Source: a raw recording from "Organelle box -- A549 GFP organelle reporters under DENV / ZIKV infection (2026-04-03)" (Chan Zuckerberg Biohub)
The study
Live A549 human lung adenocarcinoma cells, each well carrying one GFP-tagged organelle marker, were imaged in 3D every 6 h on a spinning-disk confocal under four conditions: two uninfected replicate wells, Dengue virus and Zika virus. Filming began a few hours after virus was added to the infected wells; no dose is given.

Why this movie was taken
It is one uninfected control field (well B5) among 14 control fields and 9 per virus with this marker, kept for comparison with infected wells. It was not chosen for what it shows. Left: GFP-tagged GOLGA2, a Golgi apparatus marker, as the archive's maximum projection, which may not span the whole cell depth; gamma 0.7, fixed contrast, brightest parts can saturate. Right: label-free phase of the same field, one plane. No channel marks nuclei, membranes or infection. 0.352 µm per pixel. Only 4 frames, at 0, 6, 12 and 18 h after the first frame, so cells can move, divide or detach unseen between frames. No correction for bleaching, drift or focus was added. Fields of one well may overlap and are not independent replicates.

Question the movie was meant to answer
Without virus, what do the GOLGA2 signal and the cells look like over 18 h, and does either change?

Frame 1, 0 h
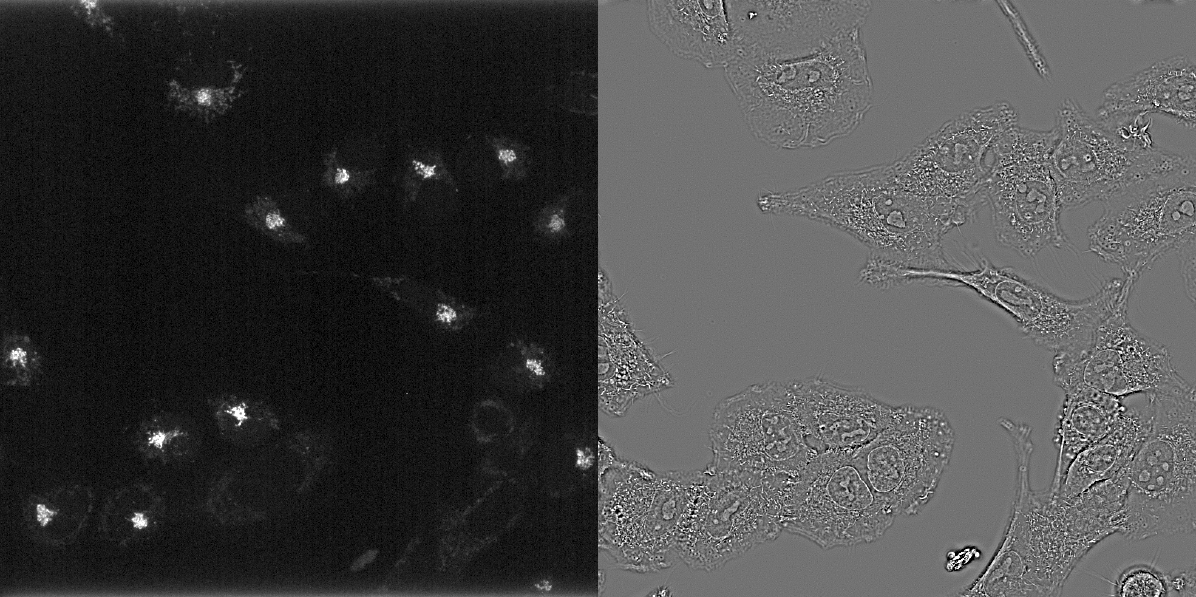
These A549 lung carcinoma cells carry GFP on GOLGA2 (GM130), a cis-Golgi matrix protein that helps tether vesicles arriving from the ER and link stacks into a ribbon. In interphase mammalian cells, dynein gathers Golgi membranes along microtubules toward the centrosome; at mitosis the ribbon is dismantled, then rebuilt in the daughters. Dengue and Zika viruses replicate on ER membranes and send new virions through the Golgi, so this virus-free field tests how much the organelle changes through ordinary growth, movement and division.

At the start, most marked cells hold an intact interphase-type Golgi: GOLGA2 forms one compact, lobed cluster beside the nucleus, with short branches or beads in several cells. A broad cell near the top instead has a dense core within a crescent of scattered elements along one side of its nucleus, so Golgi layout already varies without virus. A few cells, in the lower island and the crowded lower group, show only faint diffuse or perinuclear signal, probably from low tag expression, though a Golgi outside the projected depth is possible.

The cells are subconfluent, mostly flat and attached in small islands with visible nucleoli, and some are drawn out into long processes. One rounded cell at the lower edge still holds a compact, lobed GOLGA2 cluster, so its Golgi has not been dismantled for mitosis; it could be about to divide, respreading or detaching.

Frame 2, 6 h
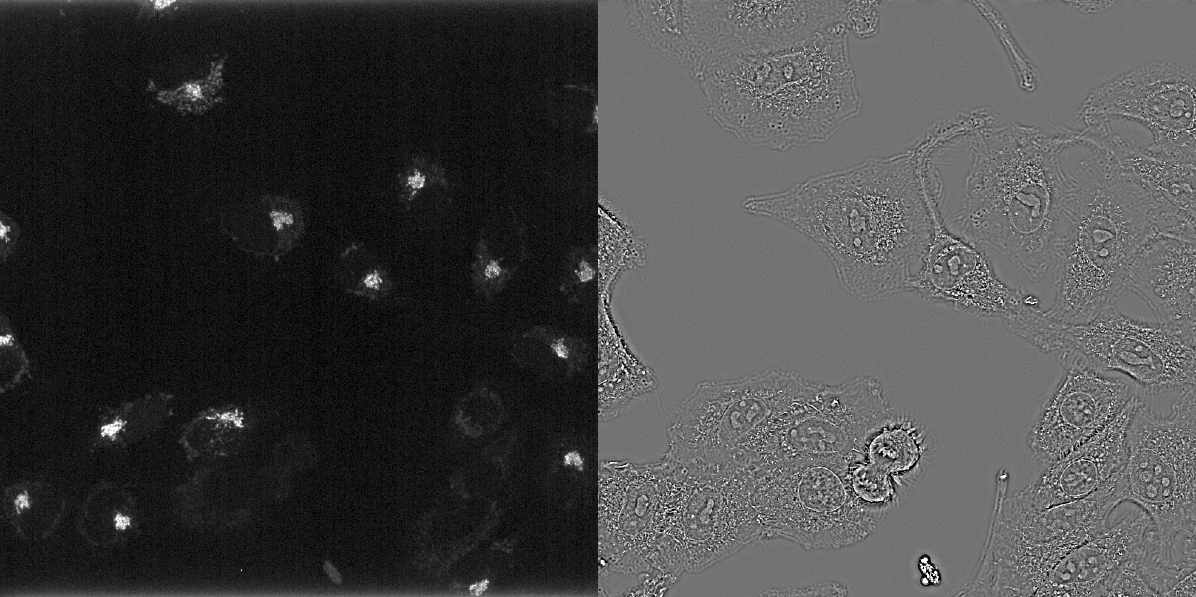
An uninfected cell at the free edge of the lower island is dividing: where a flat cell lay at 0 h, two rounded, touching cells now sit, consistent with late mitosis or cytokinesis. Their GOLGA2 signal is very faint, as it was in the flat cell, so this division cannot show how the Golgi is dismantled. Several other dim cells also stay dim, which favours low tag expression.

Golgi layout also changes without mitosis. In a flat island cell with a visible nucleus, the compact branched cluster has opened into strands along one side of the nucleus, with small elements spread across it, while neighbours keep tight clusters. The ribbon may be loosening as the cell reshapes or as it moves through its cycle: in other human cells the Golgi is compact in G1 and extends along the nuclear envelope in S and G2 (PMC7290758). In the triangular cell, if it is the same one, the Golgi has moved from the side facing the pointed tip to the opposite side of the nucleus.

No rounded cell remains at the lower edge. A flat cell with a compact Golgi now lies about 23 µm away and could be the same cell respread, but the link is uncertain.

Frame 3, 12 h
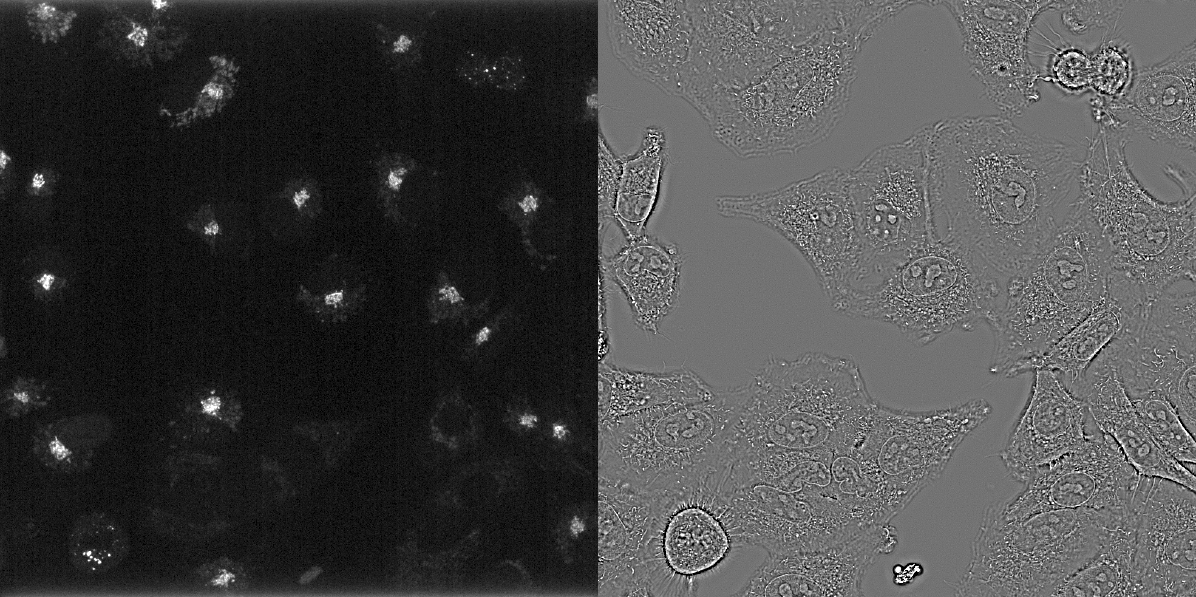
Mitosis is now taking the Golgi apart in well-marked cells, which the dim 6 h division could not show. In the lower island, a rounded cell held by retraction fibres has no ribbon: GOLGA2 is a few bright blobs in a cell-wide haze. It is probably the neighbour that had a compact cluster at 6 h. Near the top, two touching round cells, probably in late mitosis, carry scattered puncta, so their Golgi has not yet regathered. In other mammalian cells, CDK1 phosphorylates GM130 and importin-α then displaces the tether p115 from it, favouring break-up (PMC6754406).

Recovery can fit within one interval. Where the triangular cell lay, two adjoining cells each have a compact Golgi, with a little over half to three quarters of its 6 h signal apiece; they are probably daughters of an unseen division. The earlier dim pair has apparently flattened into the island, still dim.

The loosened island Golgi is compact again with a faint scattered fringe. Its total signal has not fallen, as sharing between daughters would predict, which favours reversible remodelling.

The population is also growing: marked cells rise from about 17 to 25 and cover about 73% of the field, up from 55%. Some have moved in, including newly visible cells along one side of the field.

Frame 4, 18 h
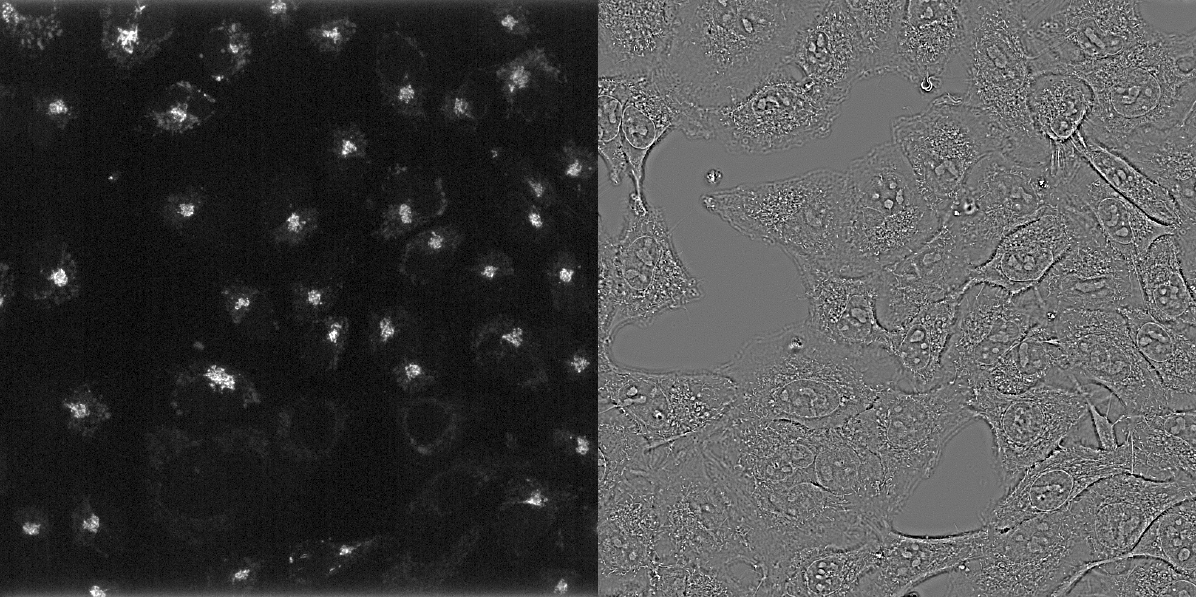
The uninfected population is filling its space, and Golgi rebuilding keeps pace. The central and lower islands have joined, and cells cover nearly 90% of the field. Marked cells rise from about 25 to about 40, most with one compact juxtanuclear GOLGA2 cluster. With the roughly 22 h cycle reported for A549 (PMC3400648), growth alone would add about a fifth in 6 h, so cells probably also moved in.

Both 12 h mitotic sites now lack dispersed Golgi. Two clusters in flat cells lie near the former rounded cell, and compact clusters lie near the former pair, probably daughters whose ribbons have regathered, though identities are uncertain. One partly rounded cell near the pair's site has a compact Golgi; it may be still respreading. The broad upper cell has also probably divided unseen: two smaller adjoining cells lie in its place, and their GOLGA2 signals together match what it held. Both Golgi remain spread, so regathering is not always complete.

The fringed lower-island Golgi has broadened, this time as one larger connected cluster rather than strands. Dim cells remain dim, some with perinuclear rings. The typical cluster carries about a third less signal than at 0 h, while total field signal has risen by about half; sharing between daughters fits this better than bleaching or loss of the protein.

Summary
In these A549 cells, GOLGA2 (GM130) reports how Golgi membranes are arranged. In other mammalian cells, dynein gathers them near the centrosome, and mitotic kinases dismantle the ribbon so that it can be shared between daughters.

At 0 h, most marked cells hold one compact juxtanuclear cluster, while a broad upper cell has an extended one. By 6 h a dim cell is dividing at an island edge, and a flat neighbour's Golgi has loosened into strands. At 12 h a rounded cell carries bright blobs in a cell-wide haze, and a touching round pair, probably in late mitosis, carries scattered puncta. That loosened Golgi is compact again with a fringe. By 18 h both mitotic sites contain compact clusters, probably in the daughters; the fringed Golgi has broadened as one connected cluster; and the broad upper cell has probably become two smaller cells, both with spread Golgi. The islands have merged. Marked cells number about 16, 17, 25 and 40 at the four times, rising through division and probably immigration.

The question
Without virus, most marked cells keep a compact juxtanuclear Golgi at all four times, and cells remain attached, spread and dividing. Individual cells do change: Golgi dispersal accompanies mitosis at 12 h, a flat cell's Golgi loosens at 6 h, and some flat cells carry extended Golgi throughout. The population becomes denser, mainly after 6 h: cells cover about 49, 55, 73 and 88% of the field. The typical cluster shrinks and carries about a third less signal by 18 h, but total field signal rises by about half and a tracked undivided cell keeps its signal. This fits sharing between daughters rather than fading, although the brightest clusters saturate. I see no lasting dispersal or widespread death. One other field of this well and one of the other control well also gained marked cells and had smaller, dimmer clusters by 18 h.

The movie answers this partly. It describes one field clearly, but 6 h gaps hide divisions, departures and Golgi recovery, and three fields cannot set the control range. Comparisons with infected wells should allow for crowding, mitotic cells and the smaller Golgi of recently divided cells.

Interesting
1. Golgi position may not follow cell shape. In the triangular cell, the Golgi faces the pointed tip at 0 h but lies across the nucleus at 6 h; two cells, probably daughters, occupy its place at 12 h. The centrosome may have repositioned, or the nucleus moved past it. The shift is fairly clear, but its cause and any link to division are guesses. Imaging every 10 min with centrosome and nuclear markers would test this.

2. Dim cells cluster and stay dim, some with perinuclear rings. They may be a related group with low or silenced tag expression, with the rings reflecting ER-like signal or autofluorescence. Persistence is fairly certain; the cause is not. GM130 antibody staining, untagged controls and lineage tracking would separate these.

3. Extended Golgi may mark cell-cycle stage as well as spreading. In human RPE1 cells the Golgi is compact in G1 and extends along the nuclear envelope in S and G2 (PMC7290758). The broad upper cell fits: its Golgi stayed extended and its signal rose by about a third over 12 h, before it probably divided. But its apparent daughters also have spread Golgi, and the lower-island Golgi loosened and compacted without losing signal, so spreading or an inherited cell trait could contribute. Confidence is moderate to low. A cell-cycle reporter, photobleaching to test connectivity and micropatterns that set spread area would separate these.

